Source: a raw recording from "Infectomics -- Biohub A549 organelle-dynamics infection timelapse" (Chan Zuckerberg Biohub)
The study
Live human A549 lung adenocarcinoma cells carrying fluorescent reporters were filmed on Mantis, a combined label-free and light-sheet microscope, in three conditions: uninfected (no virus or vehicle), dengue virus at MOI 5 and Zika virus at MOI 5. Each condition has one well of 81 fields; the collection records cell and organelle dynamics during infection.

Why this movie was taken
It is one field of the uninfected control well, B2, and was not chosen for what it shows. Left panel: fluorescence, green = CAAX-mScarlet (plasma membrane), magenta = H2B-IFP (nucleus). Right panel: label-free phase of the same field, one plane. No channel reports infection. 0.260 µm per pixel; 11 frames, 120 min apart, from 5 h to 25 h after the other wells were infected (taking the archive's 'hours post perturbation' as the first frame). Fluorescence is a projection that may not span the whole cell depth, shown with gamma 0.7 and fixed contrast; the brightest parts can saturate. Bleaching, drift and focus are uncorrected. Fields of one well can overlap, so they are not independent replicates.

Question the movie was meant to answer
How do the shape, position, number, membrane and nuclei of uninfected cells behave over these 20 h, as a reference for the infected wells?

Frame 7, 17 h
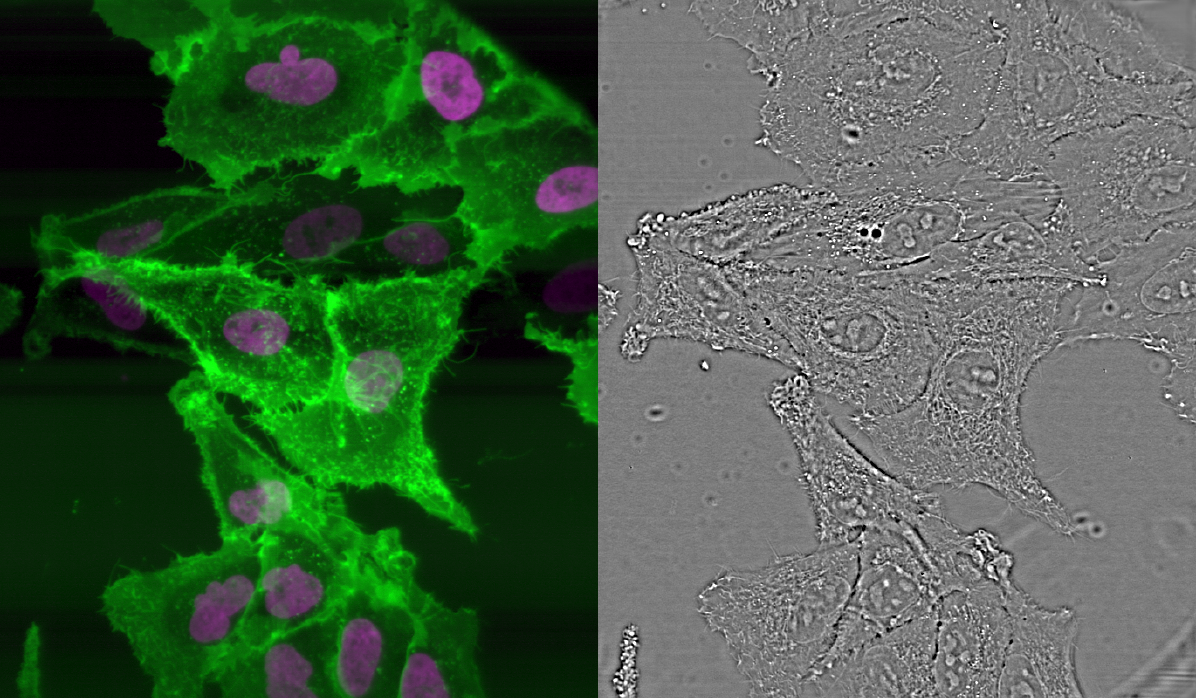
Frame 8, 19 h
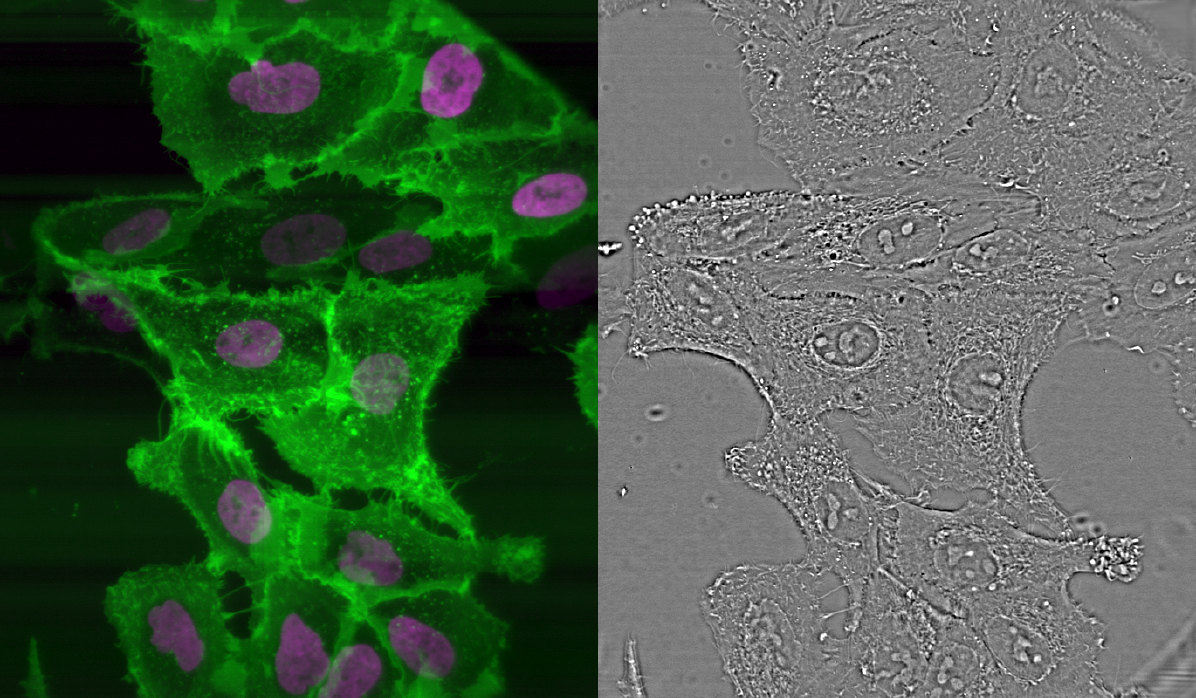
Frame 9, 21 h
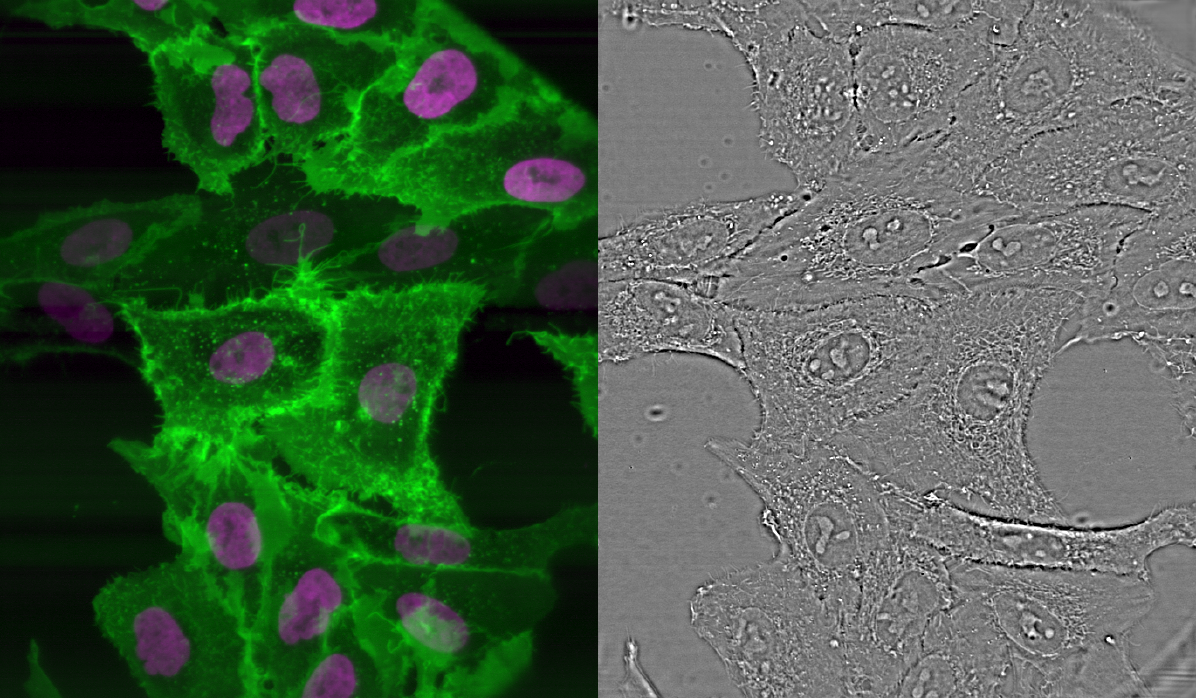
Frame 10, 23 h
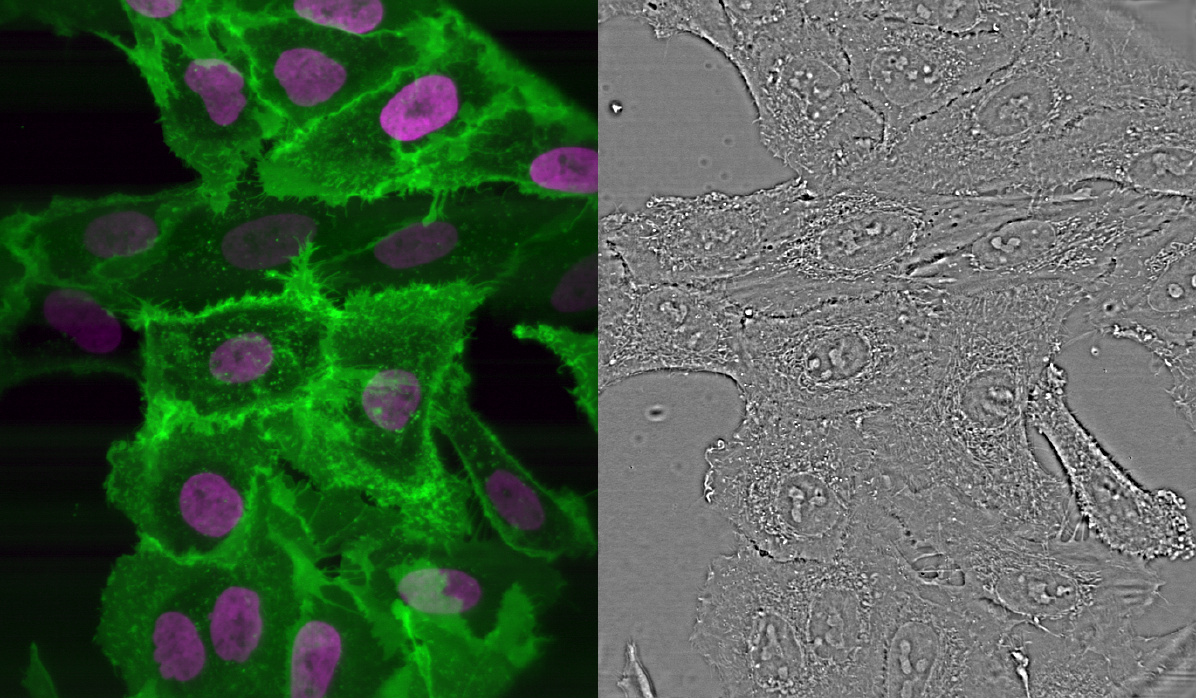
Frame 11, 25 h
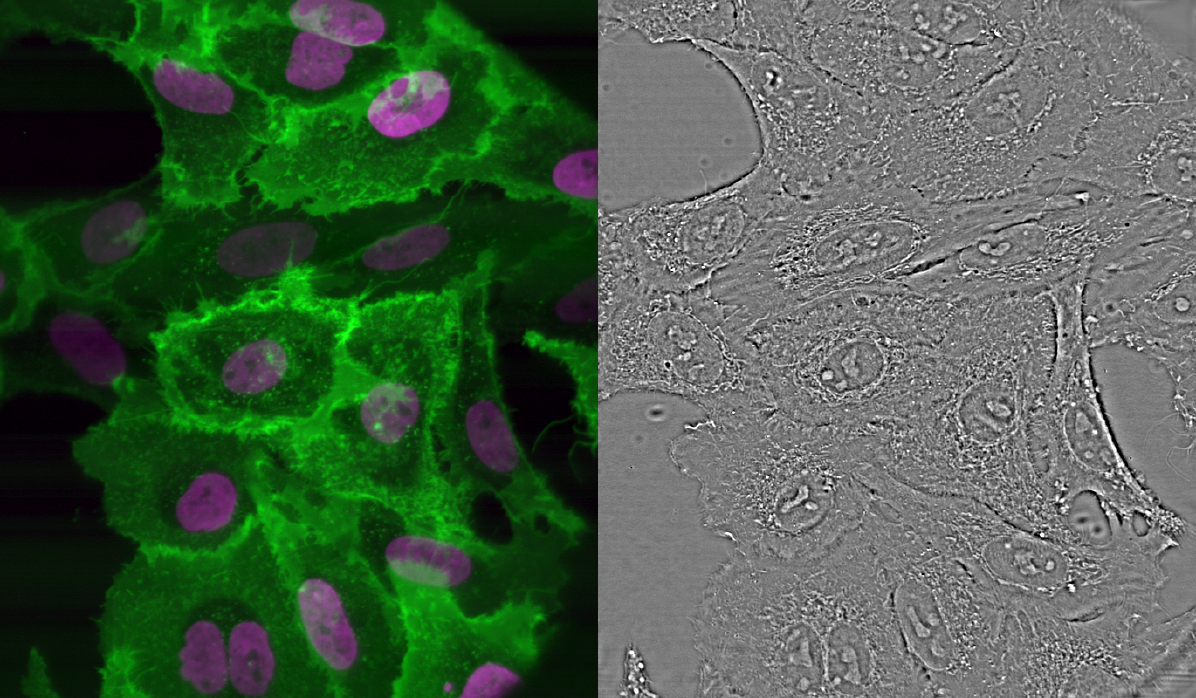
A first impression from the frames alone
Nuclei from separate cells come to touch under one granule cap with no CAAX border: fusion or complete overlap. At 21 h a CAAX-rich border separates these two cells. At 23 h the nuclei are close with no clear border, and at 25 h they touch and the granular organelles in phase form one cap over both. Because the two nuclei started in different cells, failed cytokinesis is a poor explanation. Cell-cell fusion would be unexpected in uninfected A549. One cell sliding under the other, or a border too faint or tilted to see, remains at least as likely. Either answer matters, because apparent binucleation without virus could be scored as fusion in infected wells.

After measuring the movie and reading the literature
Two separate uninfected cells appear to become one
In one uninfected culture, one pair of nuclei that sat in separate, membrane-bordered cells at 21 h lay at 23 and 25 h inside what looks like a single cell with no visible border, probably because two neighbours, perhaps recently divided sisters, joined; continuity of their contents was not tested.

The deciding tests, a z stack, later frames and a mixing dye, are not available. What follows rests on one pair of cells in one field.

Two A549 cells in the lower part of this uninfected field, each with its own nucleus and a CAAX-bright border between them at 21 h, look like one cell with two nuclei at 23 h and 25 h. The nuclei approach from 40 to 16 to 12 µm, and at 25 h share one CAAX-dark zone and one cap of phase granules.

The border loss is measured. The lowest membrane barrier on any route between the nuclei was 2.46 times nuclear level at 21 h, then 1.27 and 1.14; borders to other neighbours in the same frames stayed at 1.80–2.18 (4 of 4). Against this, a known border at 19 h scored 1.27 owing to an overlap at its nucleus, a faint real border in another field scored 1.43, and 34 of 196 close pairs score as low on the automatic metric, many because one nucleus was split. So the fall within this pair, not the low value, is the evidence.

Identity was checked. Nucleus A keeps its scalloped edge and area, so did not divide; the nucleus confusable with B keeps a smooth outline and round nucleoli. B had to move 19.5 µm, and the cell is cut by the image edge.

The first reader thought overlap or a hidden border at least as likely as fusion. Four of four known overlaps raise CAAX over the nucleus 2.3–4.6 fold; A and B show no rise. The projection may not span the whole depth, so a membrane or cell part outside it could still produce this picture.

The reader also set failed cytokinesis aside because the nuclei began in different cells. That does not follow. In chrysotile-treated cells, daughters rejoined 4–16 h into cytokinesis, one pair fusing after 7 h. Here both nuclei are lobed at 17–19 h, as after mitosis, but the mothers were partly off frame and A faces another candidate sister. Sisterhood is inferred; unrelated-cell fusion remains open. Untreated cancer lines show spontaneous fusion and cytokinesis failure at 0.2–0.4% each.

No other traced case was found in five other movies under a limited screen, with one pair unresolved. No paper accompanies the record.

Practical meaning, limited to this one case: a cell that looks newly merged and binucleate can appear in an uninfected field, so binucleation alone is weak evidence of virus-driven fusion.

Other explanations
1. A border still present but too faint, tilted or out of the projection (about 15%). For: a real faint border elsewhere scored 1.43 with a similar absolute barrier, and one known border scored 1.27. Against: this pair's own border was 2.46 at f9 and fell to 1.27 and 1.14, while its other borders in the same frames stayed at 1.80–2.18.
2. One cell lying over the other (about 8%). For: overlap is common here. Against: 4 of 4 known overlaps raise CAAX over the nucleus 2.3–4.6 fold; A and B show none. A lower cell outside the projected depth could escape this test.
3. Mistracking: A's cell was already binucleate with a nucleus below the frame, B became the nucleus at (315,659), C left (about 7%). For: A's cell runs off the lower edge; B must move 19.5 µm in 2 h. Against: one-to-one assignment; C matches (315,659) in outline and nucleoli; another nucleus moves 24.8 µm in the same interval.
4. Division of A's nucleus without cytokinesis (under 1%): area and H2B do not halve.

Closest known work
Nearest: PMC4891019 (opened, passages read). About 20% of mitotic RPE-1 and LC-HK2 cells under chrysotile regressed to one multinucleate cell after 4–16 h in cytokinesis; one RPE-1 pair approached and fused after 7 h; in some the bridge seemed resolved before fusion. Same: cells that look separate rejoin hours later. Differs: fibre-treated, other lines, lineage known.
PMC6721694 (opened, passages read): spontaneous cytokinesis failure 0.3–0.4% and spontaneous cell fusion 0.2–0.4% in unheated MGC-803 and MCF-7. Same: untreated cancer lines, both routes. Differs: not A549.
PMC8699595 (opened, passages read): review of furrow regression with chromatin bridges; mechanism only.
PMC4910772 (opened, passages read): nanotube-induced binucleation; less close.
PMC11755469 (not opened; abstract): neighbouring mononucleate cells can be mistaken for a binucleate one.
Searches on A549 and flavivirus syncytia gave no direct match. Left as new: only an apparent instance in uninfected A549 with a membrane marker.

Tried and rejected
H2B convergence (B/A mean 1.27, 1.11, 0.99) as proof of shared cytoplasm: rejected, illumination stripes and frame edge confound it. Proving sisterhood by lineage: failed, cells partly off frame. Phase-bright dots at f8–9 as a midbody: not decisive. Border metric as an automatic fusion counter: rejected, it also flags anaphase, lobed and over-split nuclei.

